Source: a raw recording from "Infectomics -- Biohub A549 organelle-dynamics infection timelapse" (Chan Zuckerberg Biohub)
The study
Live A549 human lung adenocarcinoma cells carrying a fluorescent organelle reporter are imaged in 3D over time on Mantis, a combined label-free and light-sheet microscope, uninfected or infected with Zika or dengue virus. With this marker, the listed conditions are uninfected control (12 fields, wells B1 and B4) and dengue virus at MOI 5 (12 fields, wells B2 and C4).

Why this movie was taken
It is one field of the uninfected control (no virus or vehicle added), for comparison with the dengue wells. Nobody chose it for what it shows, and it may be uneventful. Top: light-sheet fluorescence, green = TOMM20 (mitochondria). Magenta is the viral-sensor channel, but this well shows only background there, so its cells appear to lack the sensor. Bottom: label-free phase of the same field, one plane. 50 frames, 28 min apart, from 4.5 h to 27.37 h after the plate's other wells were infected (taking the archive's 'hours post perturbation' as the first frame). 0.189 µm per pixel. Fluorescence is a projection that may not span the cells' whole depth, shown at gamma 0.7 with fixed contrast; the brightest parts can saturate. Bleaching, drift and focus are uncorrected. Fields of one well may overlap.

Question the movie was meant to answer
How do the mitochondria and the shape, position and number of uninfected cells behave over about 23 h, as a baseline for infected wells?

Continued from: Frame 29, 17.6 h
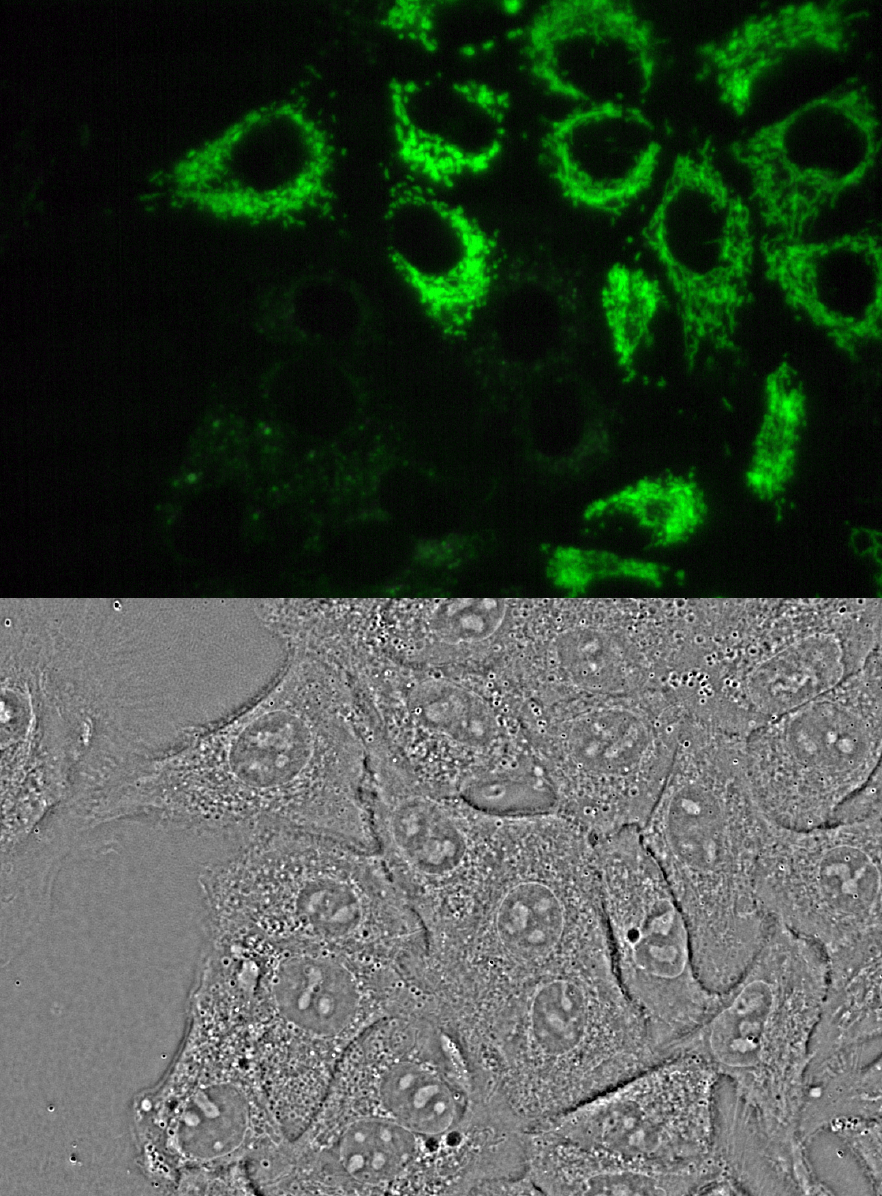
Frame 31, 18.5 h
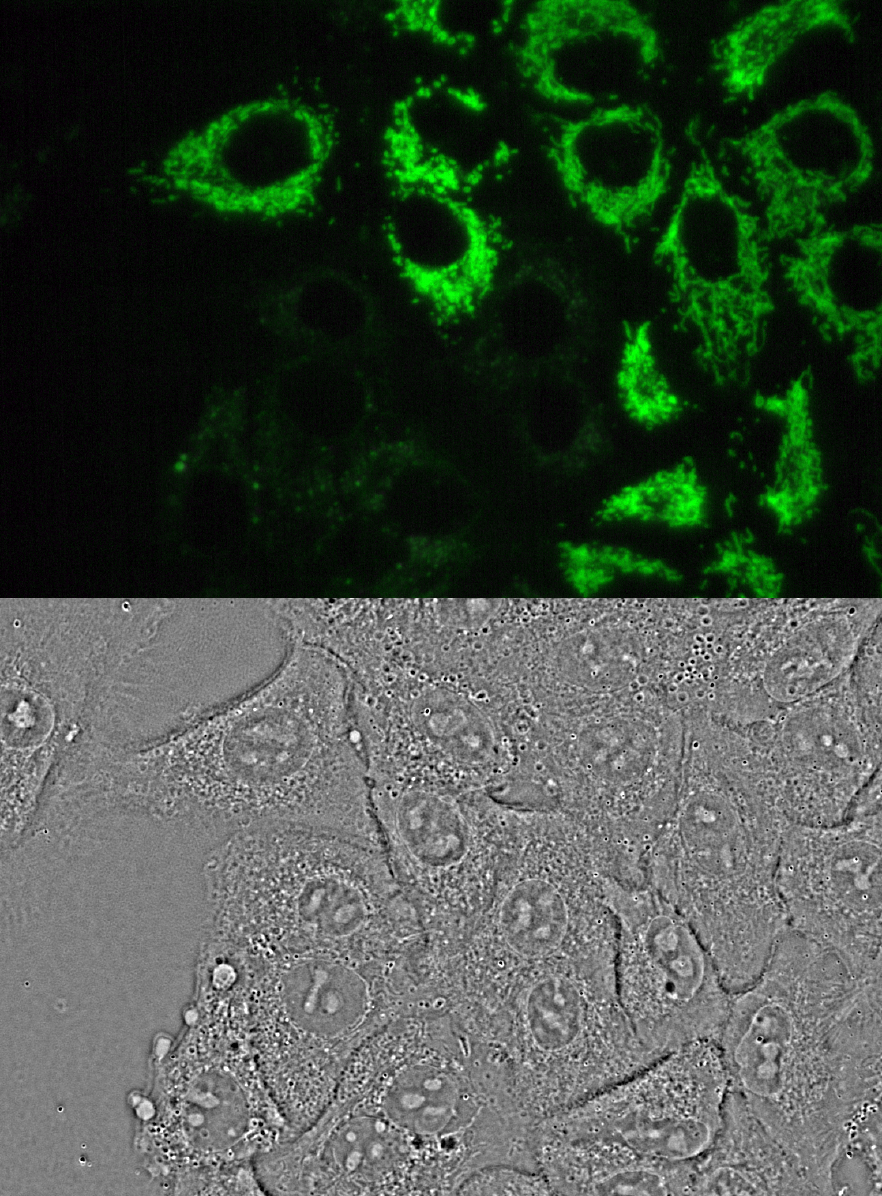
The culture stays in interphase, with no new rounding, and the two youngest daughters are redistributing their mitochondria at different rates. The sister with the long mitochondrial block now extends branches from both its ends, and by 18.5 h a few short pieces lie on the opposite side of its nucleus. This may be the start of a perinuclear ring, more than three hours after division. The daughter in the gap keeps a dense patch on one side of its nucleus, while its dark droplet moves to the lower end of the nucleus.

The elongated labelled cell spreads its tubules into a looser mesh below the nucleus. The fuller ring I described in the upper central cell was transient: short, thick pieces regroup on one side, while its right-hand neighbour's open cup closes into a ring.

An unlabelled cell at the left free edge, one of the two daughters born there at 6.8 h, now carries several round blebs or vesicles, where it had only one or two at 16.6 to 17.6 h. Its intact nucleus and nucleoli favour local edge retraction over death, though early stress is possible.

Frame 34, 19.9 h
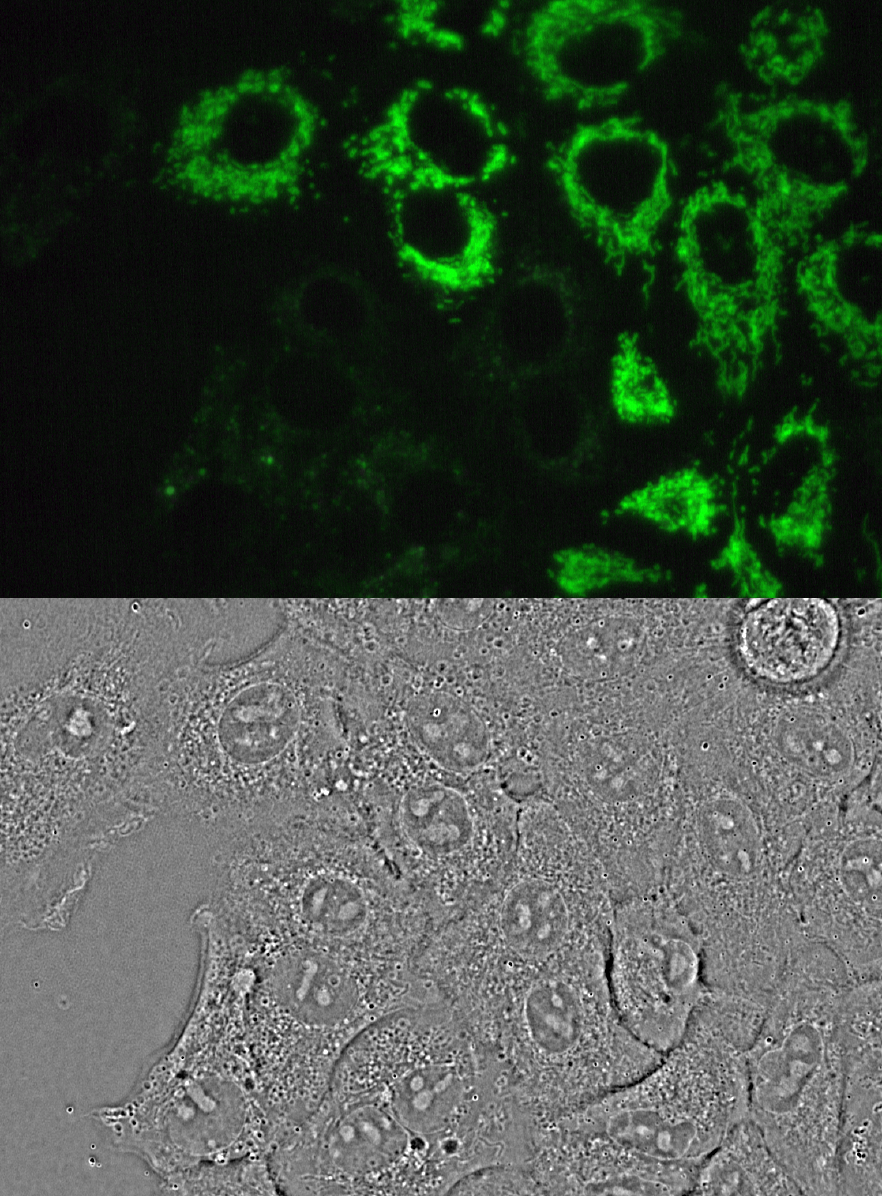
Mitosis resumes after the lull. The TOMM20-positive cell at the upper right is still spread at 19.4 h, though its nucleoli have faded, and spherical by 19.9 h, so it rounds within one frame interval. Its mitochondria are short pieces dispersed through the cytoplasm with dark spaces between them.

The far-left cell crawls inward and meets the left pointed cell, whose tapered network pulls back into a rounder ring by 19.9 h. That cell has probably lost its leading protrusion on contact, as in contact inhibition of locomotion.

The unlabelled edge cell sheds or resorbs most of its blebs by 19.4 h and then forms a smooth, concave edge anchored at a pointed foot, which supports local retraction over death.

The daughter in the gap contracts by 19.4 h, leaving strands to its neighbours, but keeps a nucleus with nucleoli and partly respreads, so this is not mitosis. Its sister's mitochondria now arch over one end of the nucleus, strengthening the case for slow perinuclear ring assembly.

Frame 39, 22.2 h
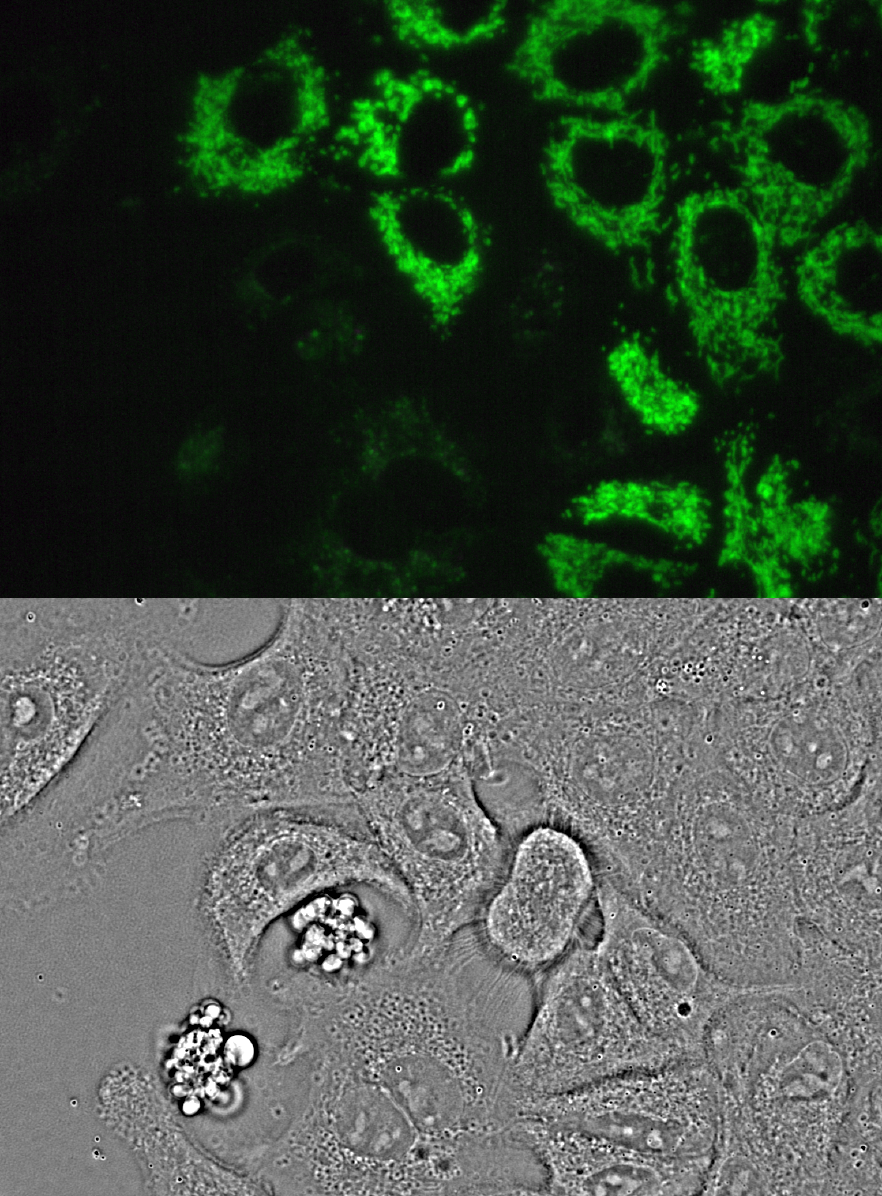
Two unlabelled neighbours at the left free edge die within about an hour, so the uninfected baseline includes some cell death. They are sisters, the two daughters of the unlabelled cell that divided here at 6.8 h, and they die about 14.5 h after birth. The edge cell is still spread at 20.8 h, contracts and blebs violently at 21.3 h, and is a detached-looking cluster of blebs by 21.8 h, when its sister above has collapsed the same way. Both lose their nuclear outlines, which fits apoptosis, but without a caspase or membrane-integrity marker the pathway is unproven. Shared inheritance could explain the timing, since A549 sisters exposed to a toxin tend to die in the same manner [PMC6039982], but signals between touching cells are also possible. The edge cell's earlier blebbing, which I read as local retraction, may have been early stress after all. The surviving upper neighbour contracts into an arch around one corpse, while cells below spread lamellae into the vacated space.

The round TOMM20-positive cell becomes two daughters by 20.4 h, which flatten by 20.8 h. At 22.2 h a central unlabelled cell has pulled in on retraction fibres, without blebs: mitotic rounding or early death are both possible. Labelled neighbours keep their networks, so death has not spread to them.

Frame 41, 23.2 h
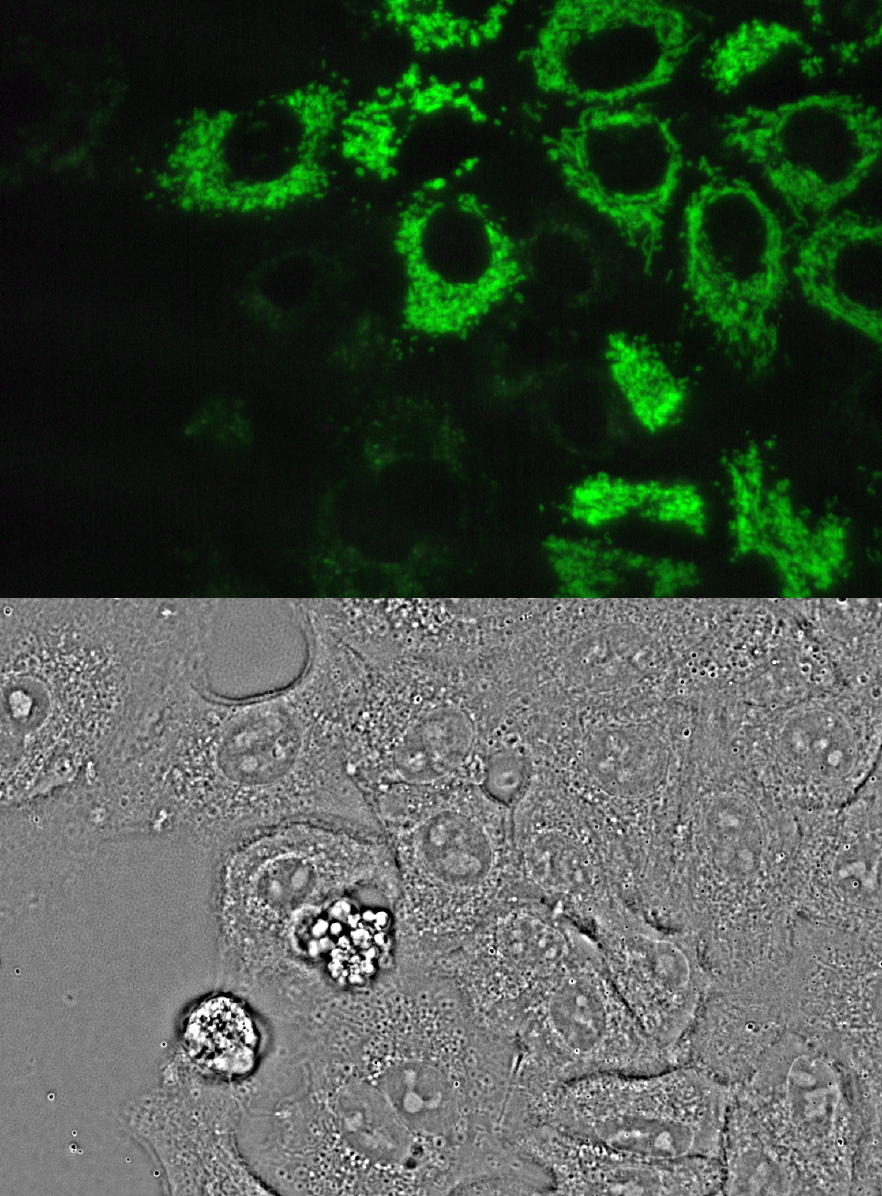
The central unlabelled cell was dividing, not dying. Its waisted shape at 22.2 h was probably already cytokinesis, and by 22.7 h two daughters have flattened into its former footprint. By 23.2 h both nuclei show nucleoli, so the return to interphase takes about an hour, as in earlier divisions. A faint ring surrounds the upper daughter's nucleus, so some cells I called unlabelled may express TOMM20 weakly, although autofluorescence is possible.

Neighbours adjust to the refilled space. The labelled cell between the arched survivor and the new daughters broadens its tapered network below the nucleus, and the pocket above the daughters shrinks, while the left pointed cell's ring opens into a one-sided cup. To the right of the daughters, a labelled cell extends a long mitochondrial tubule at 22.7 h that is much shorter by 23.2 h.

The edge corpse loses its large blebs and condenses into a compact body, with no sign of recovery. The arched survivor respreads around the other corpse; engulfment cannot be judged from one plane. No further cell dies.

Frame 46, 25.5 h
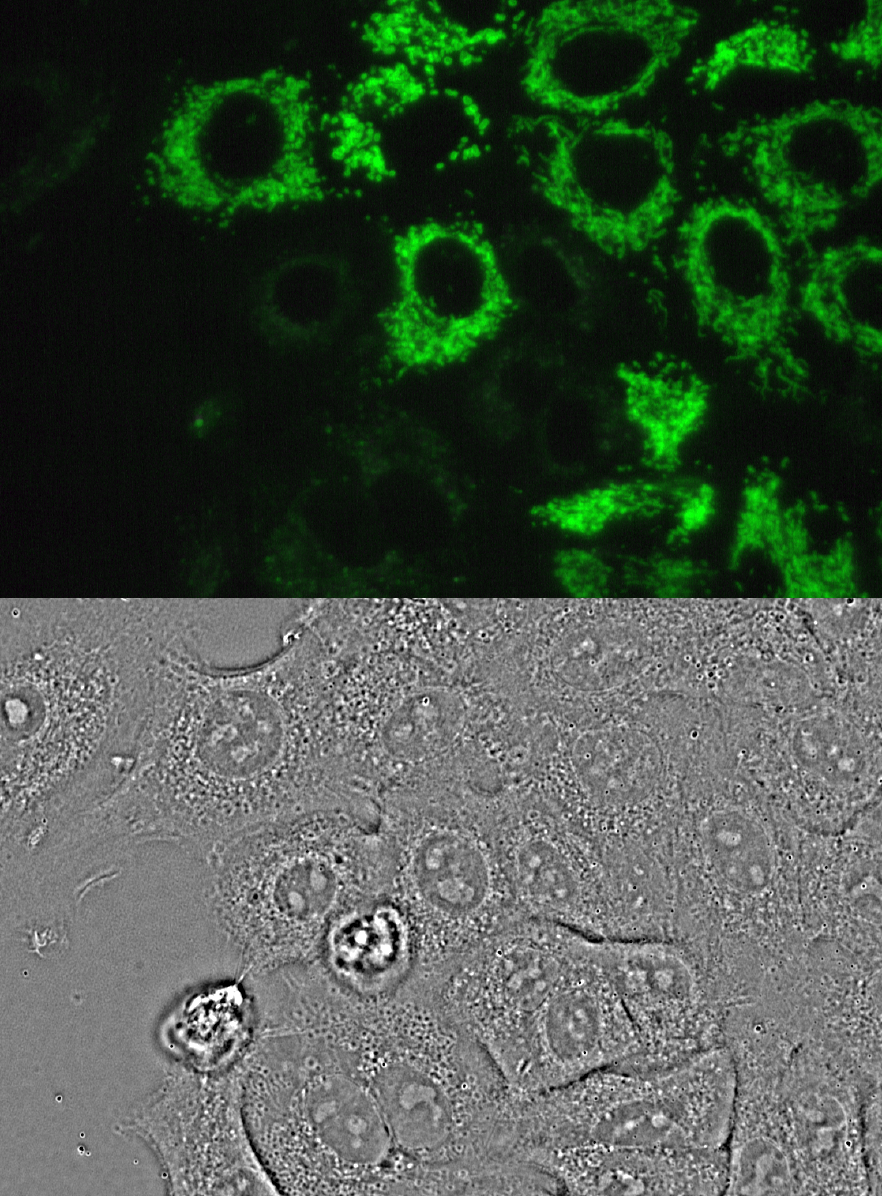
The culture stays in interphase: I see no new rounding and no further death, and its main activity is condensing the corpses and closing gaps. The corpse beside the arched survivor is still a cluster of blebs at 23.6 h but a compact sphere by 24.1 h, probably through bleb loss and late apoptotic shrinkage. Engulfment remains possible but unproven. Neither corpse is cleared about four hours after collapse, while the survivor has flattened, with clear nucleoli and a faint perinuclear ring that may be weak TOMM20 expression. The edge corpse's diffuse signal shrinks to a small spot.

The left pointed cell's open mitochondrial cup closes into a full ring by 24.6 h as the cell becomes less tapered, and the pocket above the recent daughters has nearly closed by 25.5 h. Networks remain cell-specific: the upper central cell keeps short, thick pieces while its right-hand neighbours keep tubules. The smoother networks at 25.0 h reflect brief defocus, not fusion.

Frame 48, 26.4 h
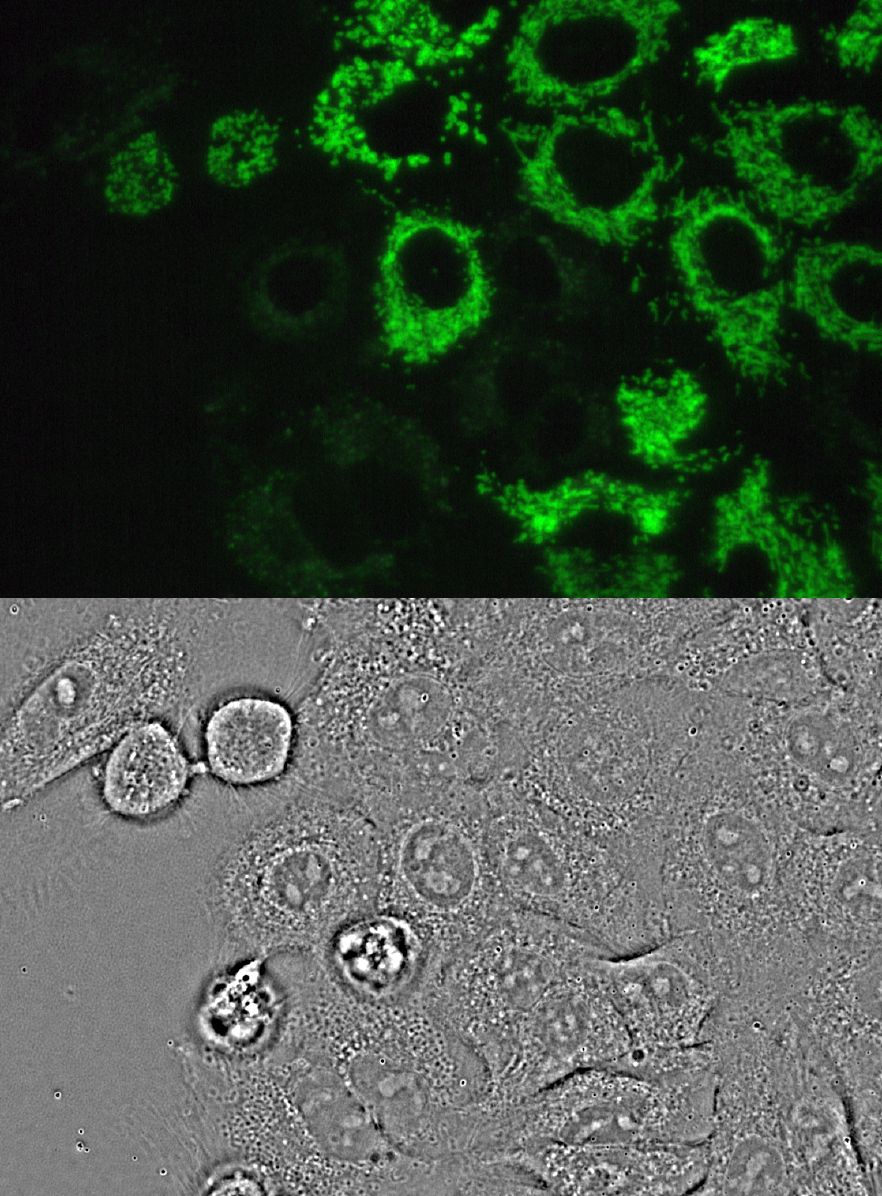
Mitosis resumes at the left edge of the island. The left pointed, TOMM20-positive cell is flat with clear nucleoli at 25.5 h. By 26.0 h it has pulled into a smooth spindle shape with no visible nuclear outline, and by 26.4 h it is two round daughters joined by a thin bridge with a small swelling, probably the midbody before abscission. Both daughters inherit short mitochondrial pieces scattered evenly through the cytoplasm. Their dimmer signal probably reflects rounding beyond the imaged depth rather than loss of mitochondria. Its ring closure at 24.6 h, which I tied to reduced tapering, may have been partly a prelude to division.

The far-left cell narrows beside the daughters. At the lower edge, an unlabelled cell retracts and a rounded body lies there by 26.4 h, while its neighbour spreads into the space; mitosis, detachment and death all remain possible. Both older corpses persist, and interphase neighbours keep their networks.

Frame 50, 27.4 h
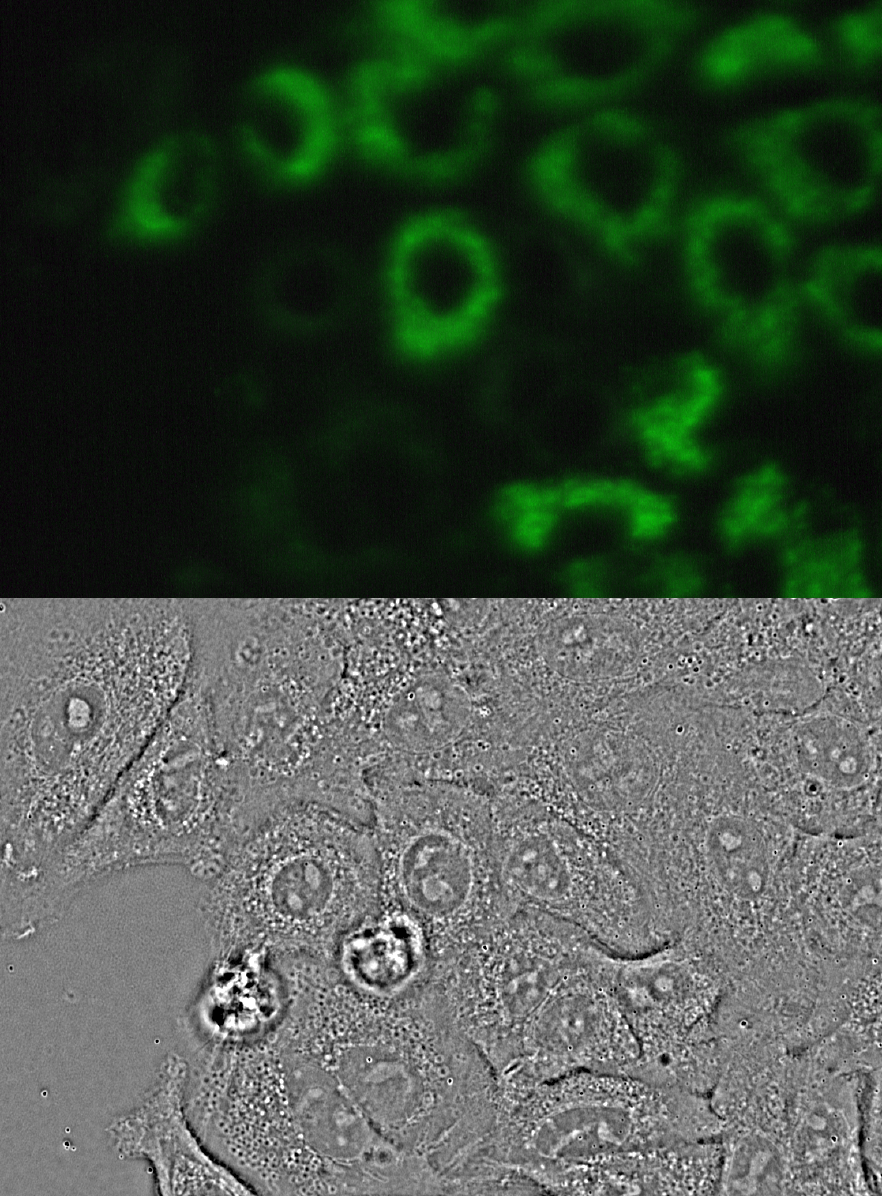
The culture ends with the newest TOMM20-positive daughters returning to interphase. Round and bridged at 26.4 h, both flatten by 26.9 h, and by 27.4 h nuclear outlines have returned. One settles against the island while its sister elongates along the far-left cell, so division helps fill the edge.

Their scattered mitochondria already surround a cleared nuclear zone at 26.9 h, then look denser on the sides facing away from each other, perhaps following the centrosomes. This takes under an hour, unlike the slow pair earlier, so post-mitotic timing varies without infection. The loss of fine tubules at 27.4 h is defocus across the fluorescence, not a mitochondrial response.

At the lower edge, a small angular cell spreads where the rounded body lay, so it was probably a dividing or briefly detached cell, not a corpse. Both older corpses remain uncleared more than five hours on. The baseline is thus proliferating, with local death and networks that reshape continually.

